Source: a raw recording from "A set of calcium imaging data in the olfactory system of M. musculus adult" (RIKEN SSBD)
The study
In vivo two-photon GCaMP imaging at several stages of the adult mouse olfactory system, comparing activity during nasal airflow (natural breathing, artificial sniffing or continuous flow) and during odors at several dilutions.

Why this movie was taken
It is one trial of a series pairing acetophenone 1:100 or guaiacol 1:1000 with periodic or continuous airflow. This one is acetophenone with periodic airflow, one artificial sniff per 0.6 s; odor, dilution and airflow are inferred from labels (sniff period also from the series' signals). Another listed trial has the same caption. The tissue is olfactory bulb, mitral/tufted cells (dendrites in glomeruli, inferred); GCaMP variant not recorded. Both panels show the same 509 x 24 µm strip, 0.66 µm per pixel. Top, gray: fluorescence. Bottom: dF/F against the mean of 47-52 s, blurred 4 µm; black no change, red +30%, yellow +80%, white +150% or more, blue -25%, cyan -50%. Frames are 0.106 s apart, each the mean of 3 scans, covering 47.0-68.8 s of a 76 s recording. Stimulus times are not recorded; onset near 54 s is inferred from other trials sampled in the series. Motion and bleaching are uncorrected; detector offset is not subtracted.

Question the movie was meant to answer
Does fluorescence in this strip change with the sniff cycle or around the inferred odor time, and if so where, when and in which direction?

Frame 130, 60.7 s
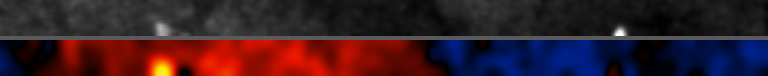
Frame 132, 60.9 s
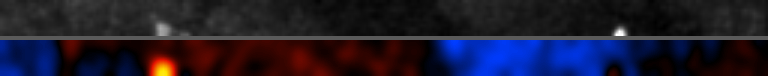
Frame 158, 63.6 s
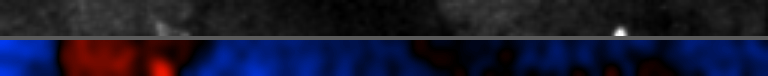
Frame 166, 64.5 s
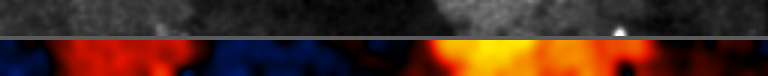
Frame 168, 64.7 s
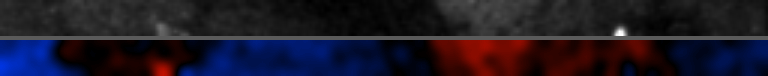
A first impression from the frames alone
One odor pulse leaves neighbouring territories with four different after-effects, not ranked by odor response size. Seen: the most odor-activated neuropil (+150% or more) nearly stops cycling and recovers by about 68 s. The patch (+80-90%) rebounds strongly. The territory around the second compact body (up to +150%) stays mildly raised and then settles. The opposite end (about +50-75% after its first peak) keeps its swing around a lower mean. Simple adaptation proportional to drive would give one ordered series. Inference: each glomerulus combines receptor adaptation and local inhibition differently, so recent odor history could remain in the spatial pattern of plain-air responses.

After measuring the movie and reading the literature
Smell leaves different lasting marks on neighbouring glomeruli
In one strip of one mouse's olfactory bulb, after a roughly six-second smell ended, neighbouring patches reacted to the following plain air in different, repeatable ways (quieter, raised, unchanged or twice as strong), and one patch went up after one odor and down after the other.

First, the limits. This is one strip, apparently one animal, two odors, one or two trials per condition. Flow and odor at the nostril were not recorded, there is no blank-valve or dose series, and sensory input was not imaged. Causes are therefore untested.

What is seen is firm. Artificial sniffs drive every territory before, during and after the odor. After acetophenone the strongest responder loses most of its sniff cycle (swing 0.36, mean -26%) and recovers within about 8 s. The territory around the second compact body is tonically raised (+29%) without larger swing. The patch dips, then cycles at twice its earlier swing until the file ends. The left end runs lower, its swing cut to 0.6 before partial recovery, so "keeps its swing" was too generous. The right end hardly changes. Odor drive does not order these effects (best R2 0.35), and repeats match (r 0.97-0.99).

The other movies separate two effects. The second-body territory is above baseline in 12 of 12 sniff cycles in each of three acetophenone movies and in 0 of 12 in each of three guaiacol movies, whatever the flow. But guaiacol also drove it harder every time, so odor and strength are not separated there. The patch rebounds in 4 of 4 periodic movies and in neither continuous one.

Residual odor is the main rival. Against it, guaiacol lowered the patch's swing while present, the swing then rose, and phase returned to baseline within 6 ms. For it, after acetophenone the phase stayed 25-31 ms early, and the increments resemble the odor response. The second-body rise lacks added swing, which argues against sniffed-in traces.

Much suppression looks like ordinary adaptation, yet not by drive alone: the strongest responder was suppressed more after the odor that drove it less under periodic flow, and the left end fell equally after different drives.

Averaging three scans cannot create it: a sniff spans 5.7 frames, and raw peak-to-trough gives the same patch gain, 1.7-2.1. Averaging over neuropil hides single cells, and one plane cannot show depth. The excerpt ends at 68.8 s, so full recovery is unseen, though second trials start normal. Drift, clipping and focus do not explain opposite signs side by side.

The general phenomenon is in print: PMC13066794 reports odor-specific persistent OFF patterns in mouse glomeruli. The flow-gated gain and its separation from a baseline shift were not found, though Patterson 2013 and the probable source, Iwata 2017, could not be read.

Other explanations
1. Adaptation proportional to drive. For: orders most guaiacol after-effects without the patch (R2 0.92-0.99 on 5 ROIs); B's and R's more negative after-effects go with their stronger odor. Against: patch rises, B rises after a strong drive, A and E ignore drive across odors. Whole account ~5%; a component ~75%.

2. Residual odor drawn in with each sniff. For: after acetophenone the patch increments (+70/+70) resemble its odor increments (+111/+74) and its phase stays 25-31 ms early; a weak trace would peak later than full odor. In continuous flow a late patch mean of +7 to +12% exists in one ROI. Against: guaiacol lowered the swing while present and phase then returned to baseline; no large elevation in continuous flow; B rises without added swing. ~30% for the patch, ~15% for B (slow unbinding of a high-affinity odorant, not sniff-gated, stays open).

3. Changed sniff flow after valve switching. Against: other territories shrink or stay flat while the patch doubles in the same frames. It cannot be measured directly. ~7%.

4. Focus drift, motion, offset, averaging or cropping. For: compact body dims after odor in continuous trials; texture 0.78 at one end of movie 110. Against: opposite signs side by side, repeatability, offset-free ratios. ~4%.

5. Random trial variation: does not fit the counts within this series.

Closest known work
Nearest opened: PMC13066794 (passages read). Mouse mitral/tufted glomerular dendrites (Thy1-GCaMP6f) plus locust neurons; acetophenone among the odors. Odor-specific OFF patterns, anticorrelated with ON, last seconds to a minute, and the authors say simple sensory adaptation cannot fully explain them. Same: persistent, odor-specific, mixed-sign after-effects in glomerular dendrites. Differs: no controlled sniff cycle in the passages read, and the term 'sniff' gave no analysis of sniff-locked swing; its OFF pattern inverts ON, whereas here B and the patch are excited both during and after acetophenone. Left as new: the flow-gated swing gain and its separation from a baseline shift that depends on the preceding odor trial type.

PMC4585128 (passages read): 30 s odor reduces later glomerular odor responses uniformly whatever their intensity, attributed to the periphery. Same: lasting reduction in glomeruli. Differs: tests odor responses, not plain-air cycles; no mixed sign.

PMC8059884 (passages read): glutamate signals in some glomeruli return slowly to baseline after odor, a possible input-level source for B.

PMC3610170 (passages read): sniff changes can mimic offset responses in awake mice; sniffing is artificial here.

PMC6397952 (passages read): mitral/tufted cells signalling concentration decrements, cell level.

PMC7378796 (passages read): sniff-locking of sensory and output neurons; no post-odor plain-air effect in those passages.

PMC5719977 (opened): terms searched gave no post-odor air result.

PMC3578271: abstract only, offset coding by juxtaglomerular cells.

Patterson, Lagier and Carleton 2013, odor afterimage (PMC3761593): not in the open collection, title only. Matsumoto et al. 2009, odor-induced persistent discharge: citation only.

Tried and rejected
Absolute dF/F ranking was set aside: the gray panel's floor is removed and inflates percentages. Whole-strip correlation overstates similarity between odors (0.71-0.84) because the patch dominates it; without the patch, -0.27 to 0.01. That B's rise is just the decaying body was rejected: the ROI excludes it and sub-ROIs in both strip halves rise; only one sub-ROI, at B's lower edge in movie 107, is negative. The statement that patch phase returns to plain air after both odors was rejected by bootstrap: true for guaiacol (2 of 2), not acetophenone (0 of 2). 'Odor-specific' for B was narrowed, as drive differs in the same direction. Body brightness is ambiguous as a focus monitor: it saturates and rises with odor. R2 1.00 on four ROIs is not evidence. Continuous-flow swing ratios are at noise level and were not used.

